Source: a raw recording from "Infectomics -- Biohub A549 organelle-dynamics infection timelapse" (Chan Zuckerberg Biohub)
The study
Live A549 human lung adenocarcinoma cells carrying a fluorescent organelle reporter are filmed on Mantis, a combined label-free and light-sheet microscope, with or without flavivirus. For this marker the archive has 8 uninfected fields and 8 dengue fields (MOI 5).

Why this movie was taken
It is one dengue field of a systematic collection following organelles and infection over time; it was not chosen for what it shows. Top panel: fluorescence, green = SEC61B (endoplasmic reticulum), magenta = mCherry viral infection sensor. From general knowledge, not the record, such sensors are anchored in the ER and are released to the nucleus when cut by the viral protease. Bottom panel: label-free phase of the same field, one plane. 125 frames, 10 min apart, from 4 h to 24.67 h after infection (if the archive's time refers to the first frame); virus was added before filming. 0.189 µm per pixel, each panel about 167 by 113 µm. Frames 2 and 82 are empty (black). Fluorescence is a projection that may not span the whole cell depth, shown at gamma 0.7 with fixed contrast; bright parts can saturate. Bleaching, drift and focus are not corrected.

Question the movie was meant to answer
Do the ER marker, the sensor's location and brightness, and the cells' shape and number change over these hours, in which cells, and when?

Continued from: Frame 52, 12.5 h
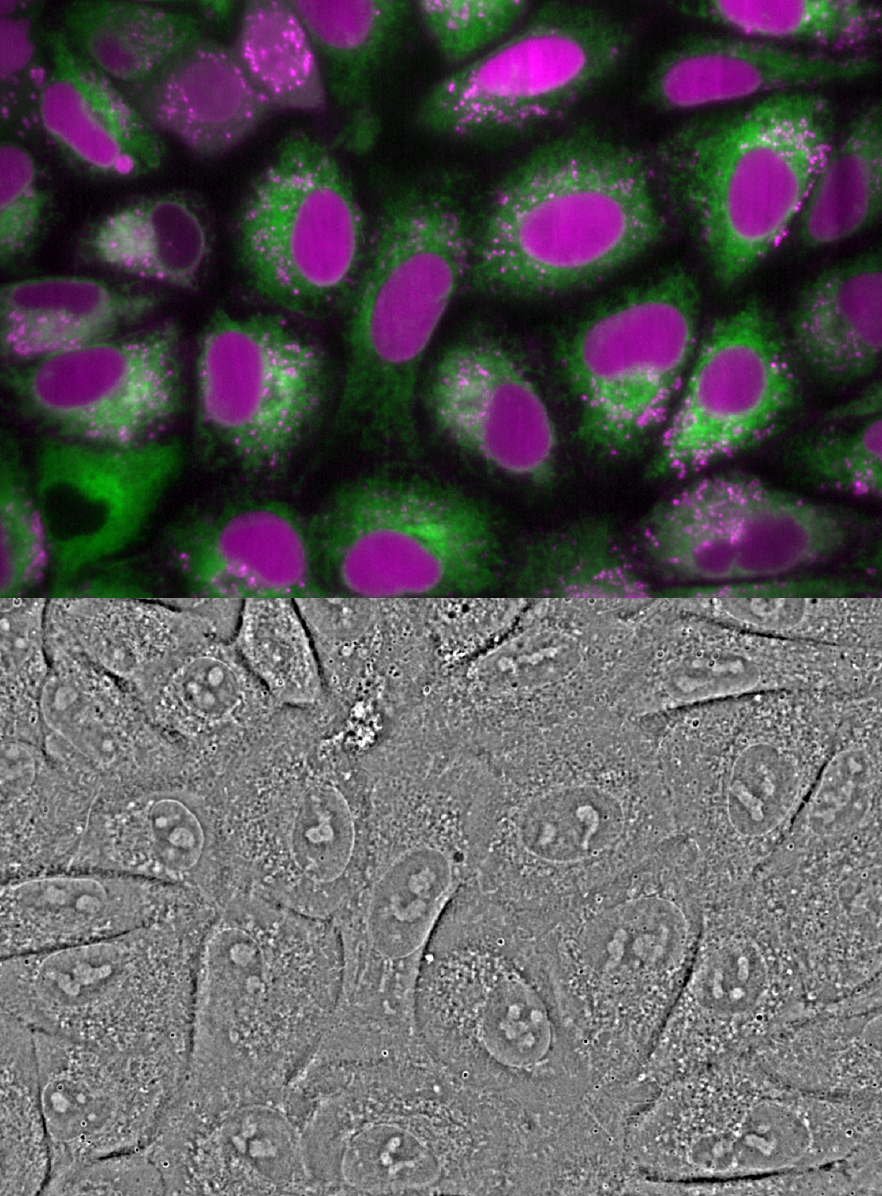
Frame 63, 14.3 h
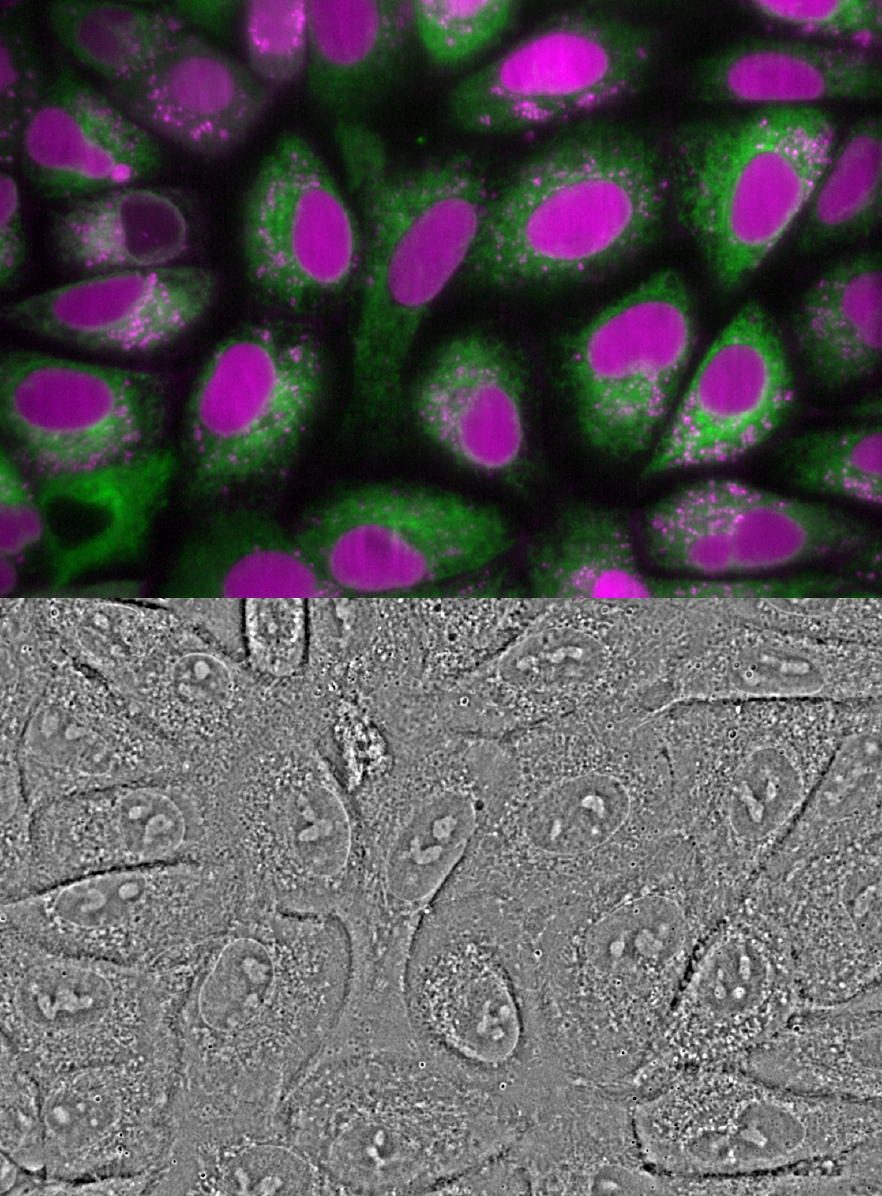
The protease readout is probably recruiting later cells, so sensor release is not synchronous across the sheet. The lobed-nucleus cell at lower right, dim at 12.5 h, gains nuclear sensor from about 13.7 h. At the left, the elongated cell and its lower neighbour brighten in the nucleus over the same interval, and the neighbour's diffuse cytoplasmic sensor fades, as cleavage and import predict. The small cell above them keeps a dark nucleus, which argues against a field-wide imaging effect. Its cytoplasmic haze also thins, however, so cytoplasmic fading alone is weak evidence of cleavage.

SEC61B does not consolidate into lasting structures. The bright ER in the bottom-centre cell disperses and the lower touching cell's patch loosens, weakening the earlier suggestion of viral remodelling. At upper left, the sensor-filled body now looks joined to its nucleus by a tapered extension, favouring a nuclear bleb over a micronucleus.

The central compact cell draws in around a smaller nucleus, but it stays attached with its nucleoli visible, and no cell dies.

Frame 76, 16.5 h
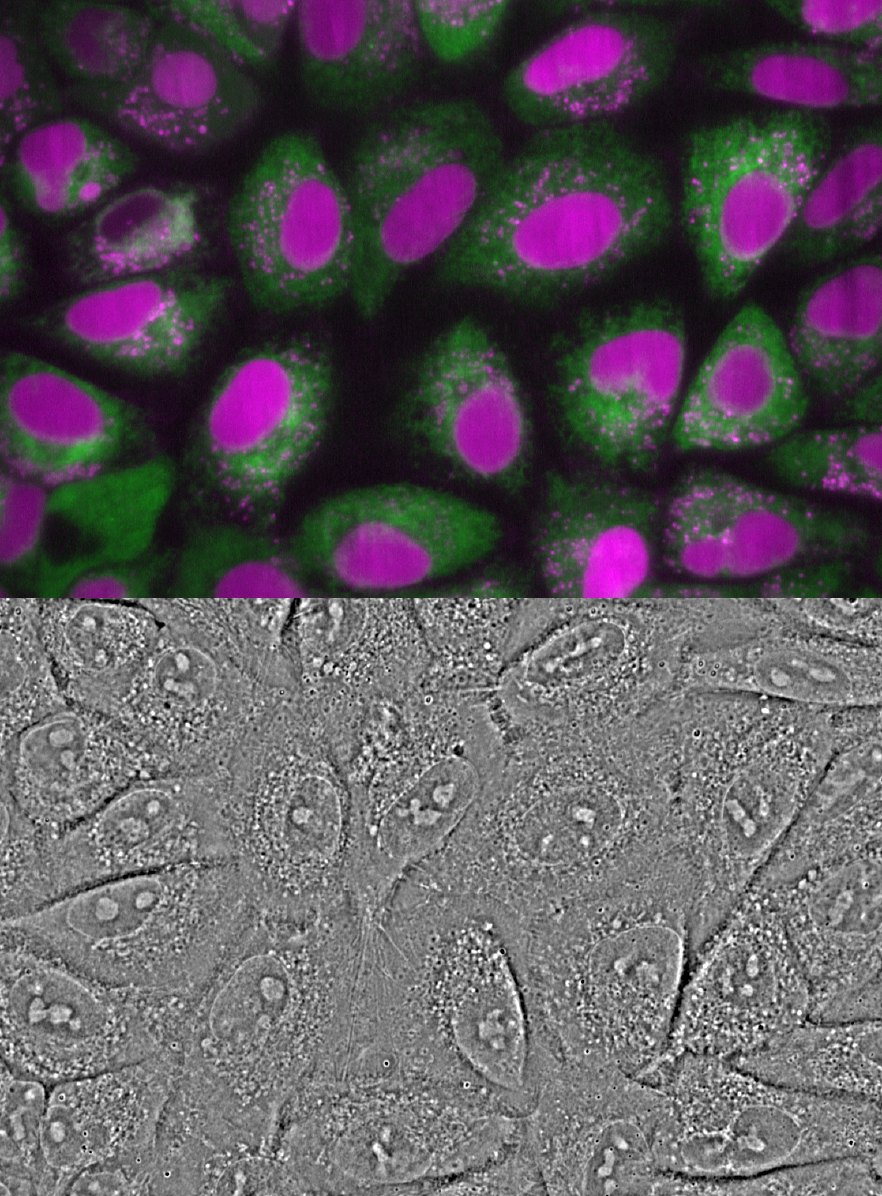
The cells are now mostly crawling and reshaping, while sensor release proceeds unevenly. The elongated central cell pulls in its long rear process: its SEC61B-filled tail narrows by 15.8 h and is a short tip by 16.5 h, with fine fibres left below it in phase, probably retraction fibres after contraction and loss of adhesion. The lower touching cell's nucleus bends further into a kidney shape around ER and sensor puncta, another deformation that need not be viral.

Nuclear sensor strengthens in the left-of-centre cell and the elongated cell at the left. The small dark-nucleus cell shows only a faint haze there at 16.5 h, too late and weak to call cleavage. In the right touching cell, nuclear sensor falls by about a sixth after 15.3 h as SEC61B also dims, and the earliest bright cell's nucleus falls by a similar fraction. Cleavage itself is not reversible, so probably turnover, leakage or a local focus change is responsible; nuclear brightness is therefore not a cumulative count of cleavage.

SEC61B shows no lasting viral-like structure, and no cell clearly divides or dies.

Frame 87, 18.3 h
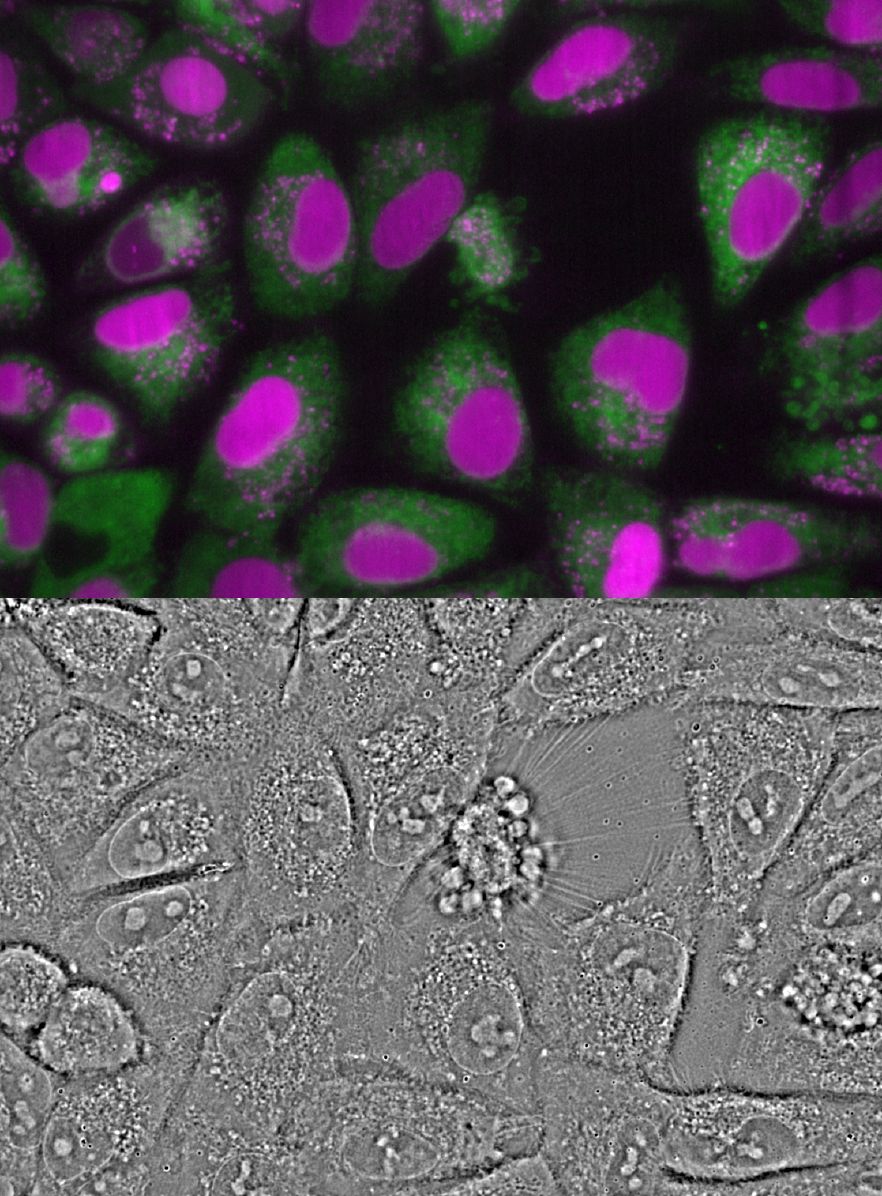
Two sensor-positive cells die abruptly, the first clear deaths in this sheet. The right touching cell stays spread until 17.7 h, its nuclear sensor down by more than a quarter since 15.8 h; by 17.8 h it has pulled in and is blebbing, and by 18.0 h it is a mass of SEC61B-containing blebs. The sensor around its nucleus holds steady while the nucleus dims, so a leaking nuclear barrier is possible, but turnover would fit too. The broad cell right of centre dims only slowly, much as its neighbours do: it keeps a filled nucleus and nucleoli at 18.2 h, then collapses by 18.3 h, leaving retraction fibres and bare substrate. Blebbing and contraction suggest apoptosis, probably through caspase-driven actomyosin contraction. Dengue may be the trigger, but cells with equal or brighter nuclear sensor survive, so brightness does not predict death.

At the left, a cell with strong nuclear sensor rounds by 17.7 h, blebs as it divides, and yields two daughters with sensor-positive nuclei by 18.3 h. Sensor release therefore does not preclude division.

The upper-left sensor-filled body now looks compact and separate from its nucleus, reviving the micronucleus interpretation.

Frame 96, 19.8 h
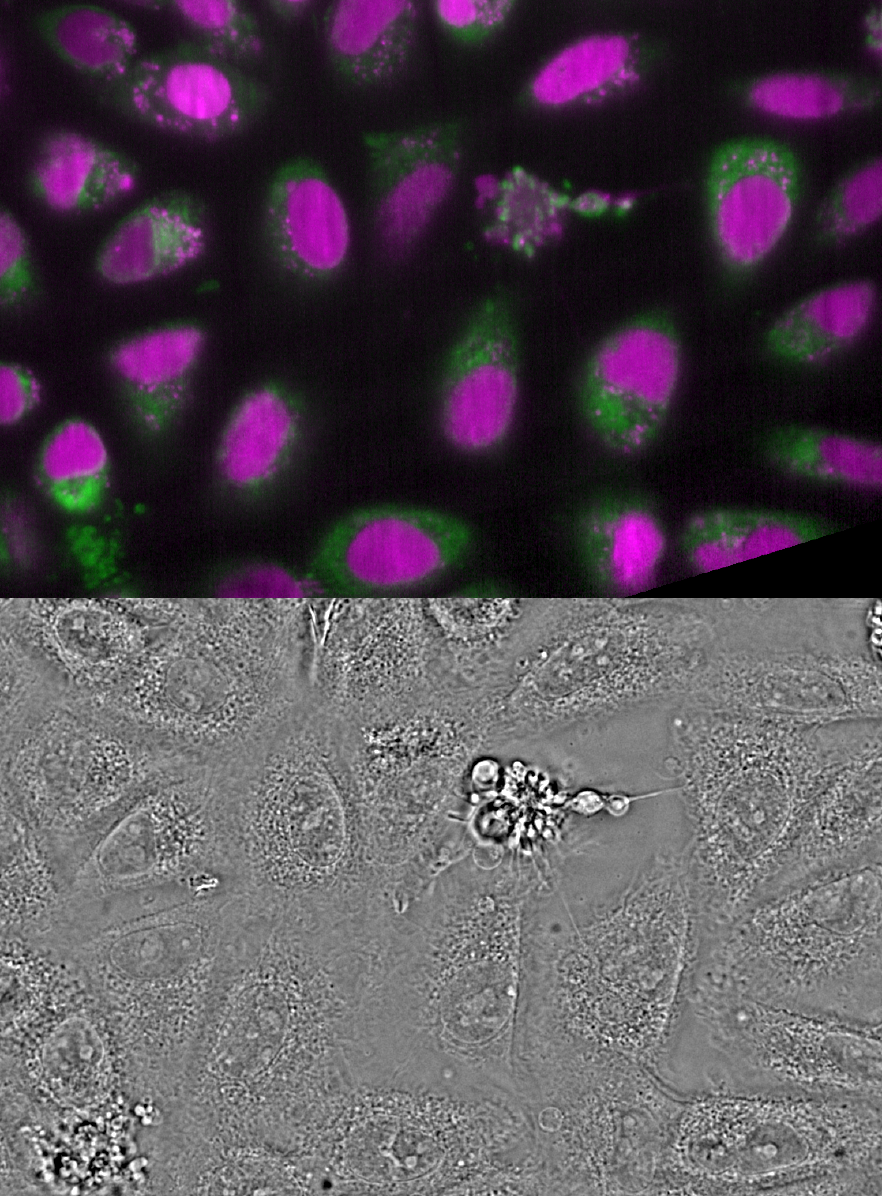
Apoptotic-looking death is now breaking cells apart, and it reaches a cell with no obvious sensor signal. The broad cell's remains throw off separate phase-visible blebs by 18.8 h and compact by 19.3 h. A beaded strand then stretches across bare substrate by 19.8 h, perhaps an apoptopodium-like extension or membrane pulled along a retraction fibre. At lower left, the diffuse-SEC61B cell stays spread at 18.8 h, collapses by 19.0 h and breaks into SEC61B-containing fragments. Without a usable sensor readout its infection status is unknown, so this death cannot be pinned on dengue.

The lower daughter of the recent division flattens while SEC61B concentrates beside its sensor-filled nucleus; ordinary post-mitotic reorganisation could explain this. The cell below the broad cell's remains extends ER upward, probably spreading into vacated space. The small dark nucleus is still dimmer than its neighbours, but its sensor has roughly doubled since 16.5 h, so late protease release there is now plausible. The sheet-wide loss of peripheral ER and puncta at 19.8 h coincides with an abrupt focus and field shift, while phase shows cells still spread, so it is not ER collapse.

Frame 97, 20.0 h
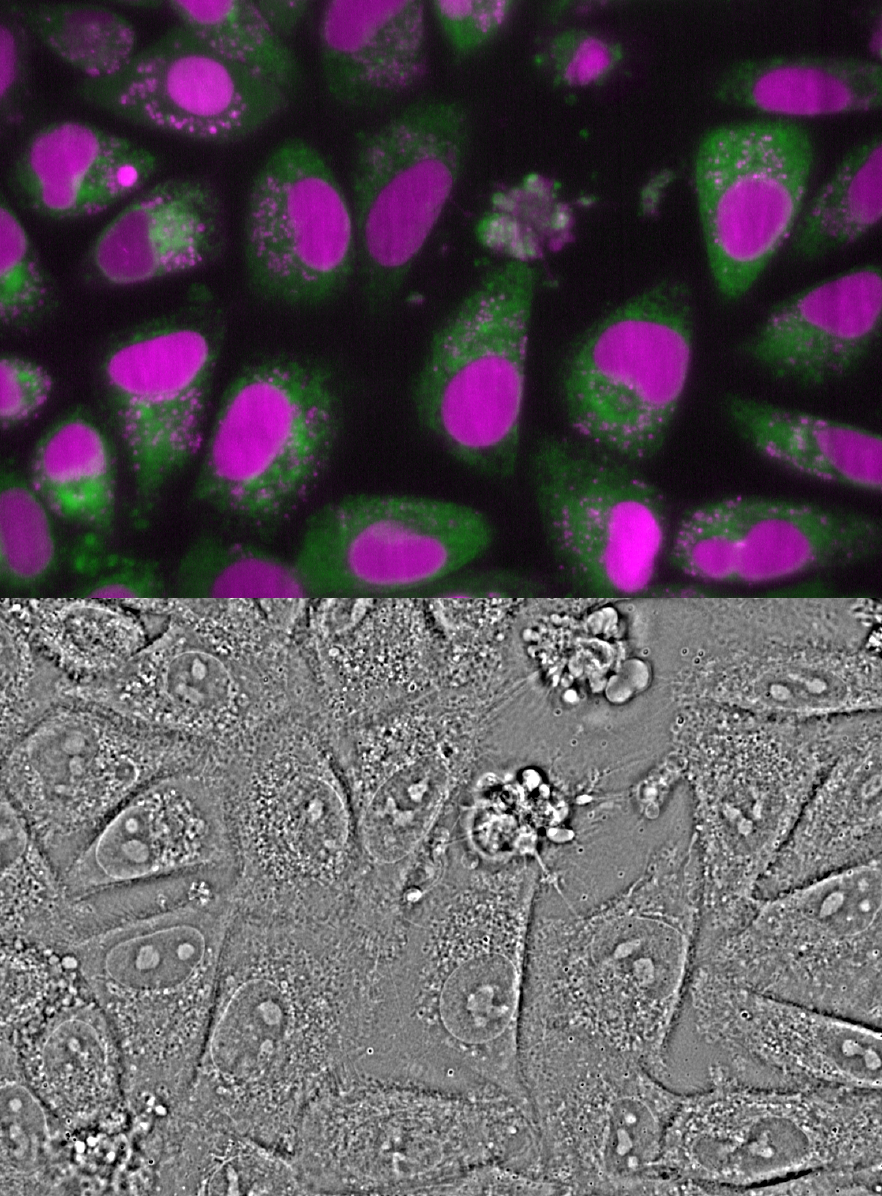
The first cell to fill its nucleus with sensor now dies, the third sensor-positive death, while the rest of the sheet proves intact. This elongated cell, the early candidate, lies above the broad cell's remains and is spread with a sensor-filled nucleus and visible nucleoli at 19.8 h. Ten minutes later it is a cluster of blebs around a small, bright sensor-filled core, with fine retraction fibres and newly bare substrate beside it. Such fast contraction again suggests apoptosis, probably with nuclear condensation. It comes about 14 h after its nuclear sensor began to rise, although that signal had drifted down by about a quarter since 15 h. Dying next to an earlier corpse could be coincidence, shared infection or lost neighbour contact; several cells with similarly bright nuclei survive.

The earlier corpse's beaded strand has broken, and a SEC61B-containing fragment now lies against the right-hand neighbour; no uptake is visible.

Surviving cells again show peripheral ER and sensor puncta as focus returns, confirming that their loss at 19.8 h was optical. Their nucleoli persist. The upper-left sensor body is now sharply round and apart from its nucleus, supporting a micronucleus, and the small dark nucleus remains dimmer than its neighbours.

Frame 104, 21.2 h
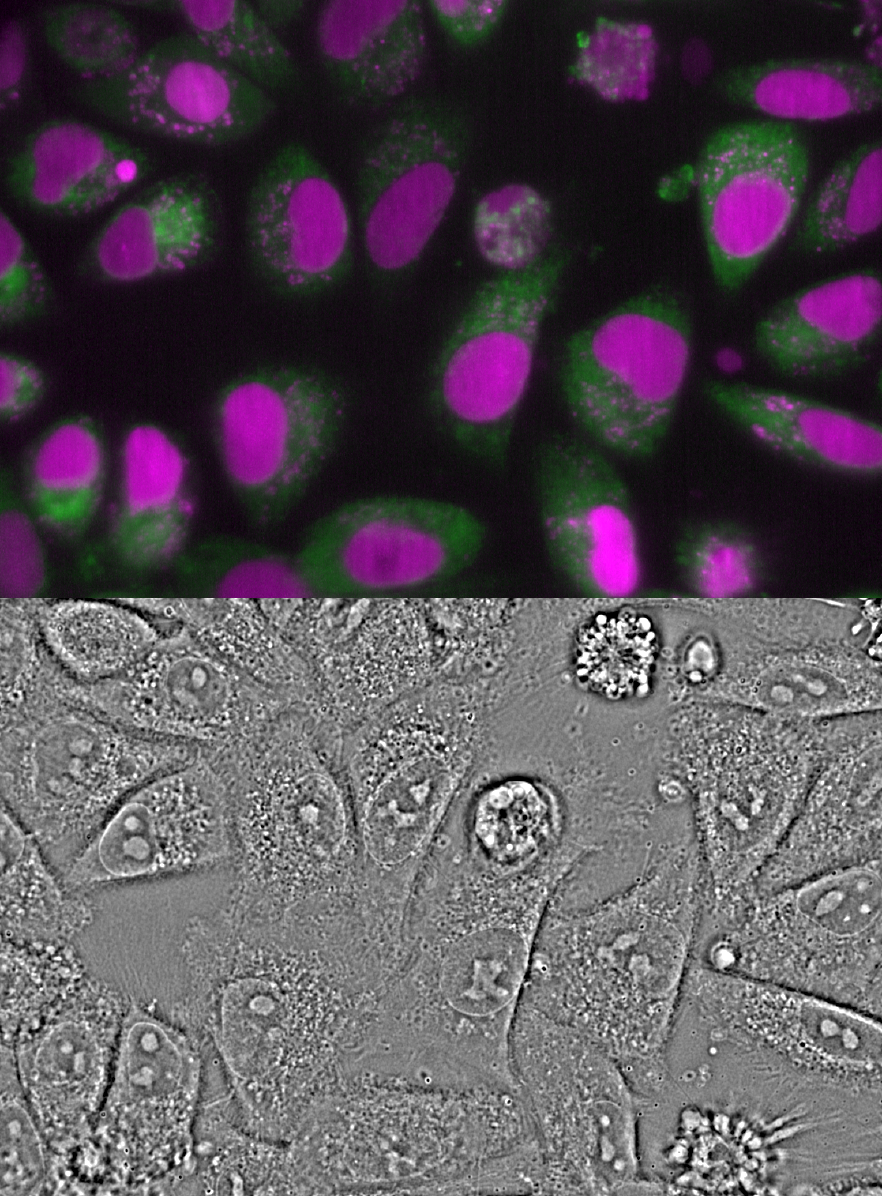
A fourth sensor-positive cell dies: the lobed-nucleus cell at lower right. It is still spread at 21.0 h, but by 21.2 h it is a blebbing mass around a sensor-filled core, anchored by retraction fibres. Collapse within about 10 minutes again favours apoptosis. This cell gained nuclear sensor late, around 13.7 h, so death does not simply follow the order of sensor release.

Earlier corpses keep changing. By 20.7 h the broad cell's remains swell into a smooth sphere, perhaps secondary necrosis as membrane integrity fails. The upper corpse's bright sensor core gives way to patchy signal after a sensor-filled bleb protrudes at 20.3 h, probably through fragmentation or leakage.

At the left, the elongated cell retracts from its upper edge toward the lower-left corpse, baring substrate crossed by fine fibres. Its nucleus turns upright and narrows, but nucleoli persist, so this is not yet death. The small dark nucleus keeps filling, to more than twice its 16.5 h level; compaction could add to this, but late cleavage now fits better. Just above left of centre, another cell's nuclear sensor begins to fall after about 20.5 h although the cell stays spread.

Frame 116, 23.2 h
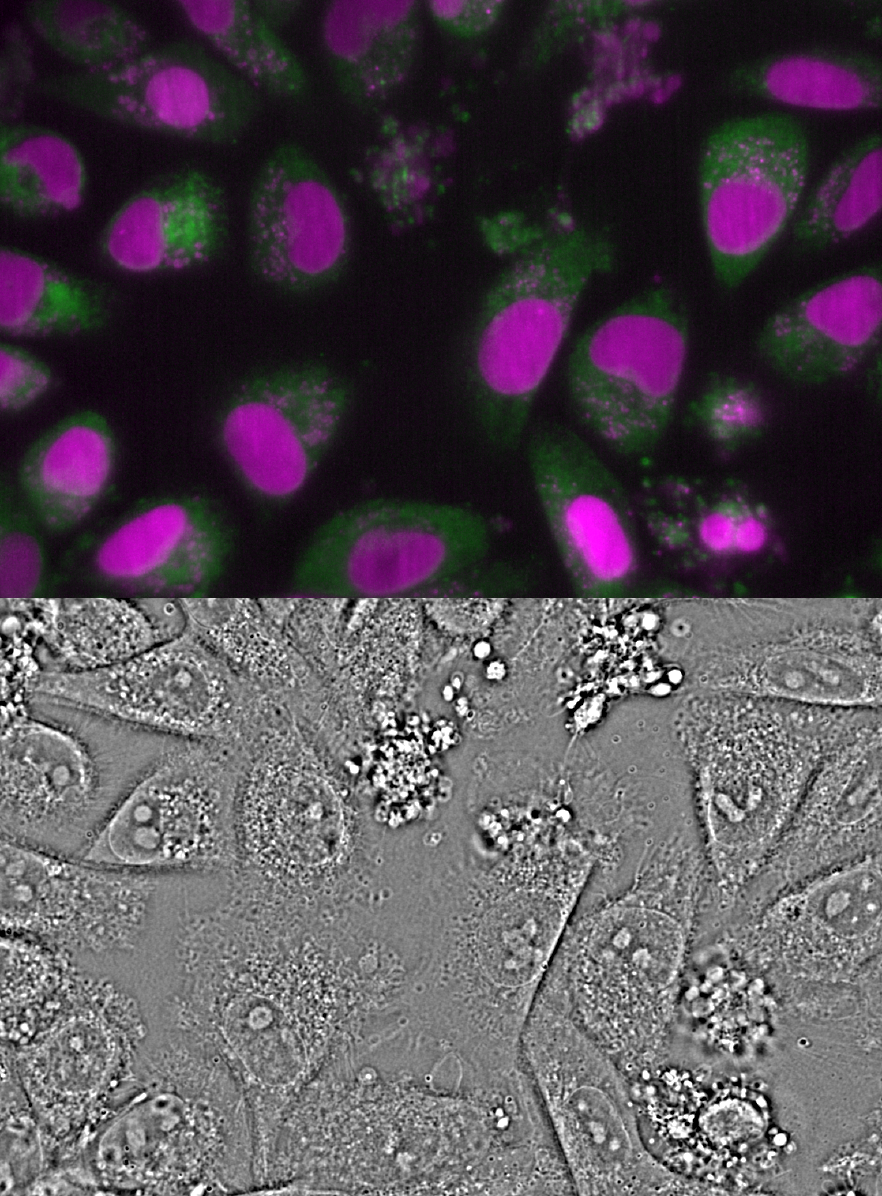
Death is accelerating: three more sensor-positive cells collapse, again abruptly. The elongated cell left of the broad cell's remains is spread with clear nucleoli at 21.2 h and blebbing by 21.3 h. Its sensor first stays in a small round core, probably the condensed nucleus, which breaks into faint patches by about 22.2 h. A cell at the upper-left edge blebs by about 22.3 h, and the spindle-shaped cell at lower right, intact at 22.8 h, has shrunk around a small sensor core by 23.2 h. This again resembles apoptosis, but the brightest nuclei, including the bottom-right survivor's, persist, so protease-sensor brightness still does not predict death. In two still-spread cells, left of centre and bottom centre, nuclear sensor falls by a quarter or more while bright neighbours decline less.

The broad cell's swollen sphere gives way by 21.7 h to flattened, SEC61B-bearing debris with little sensor, supporting membrane rupture and secondary necrosis. The lobed-nucleus corpse now holds two round sensor bodies, nuclear fragments or its condensed lobes.

At the left, the narrowed nucleus swings sideways by 21.8 h and its cell survives. The presumed micronucleus meets its nucleus by 22.2 h and is no longer distinct by 22.8 h; overlap or rejoining could explain this. The once-dark small nucleus is now clearly filled. Surviving ER shows no lasting viral-like structure.

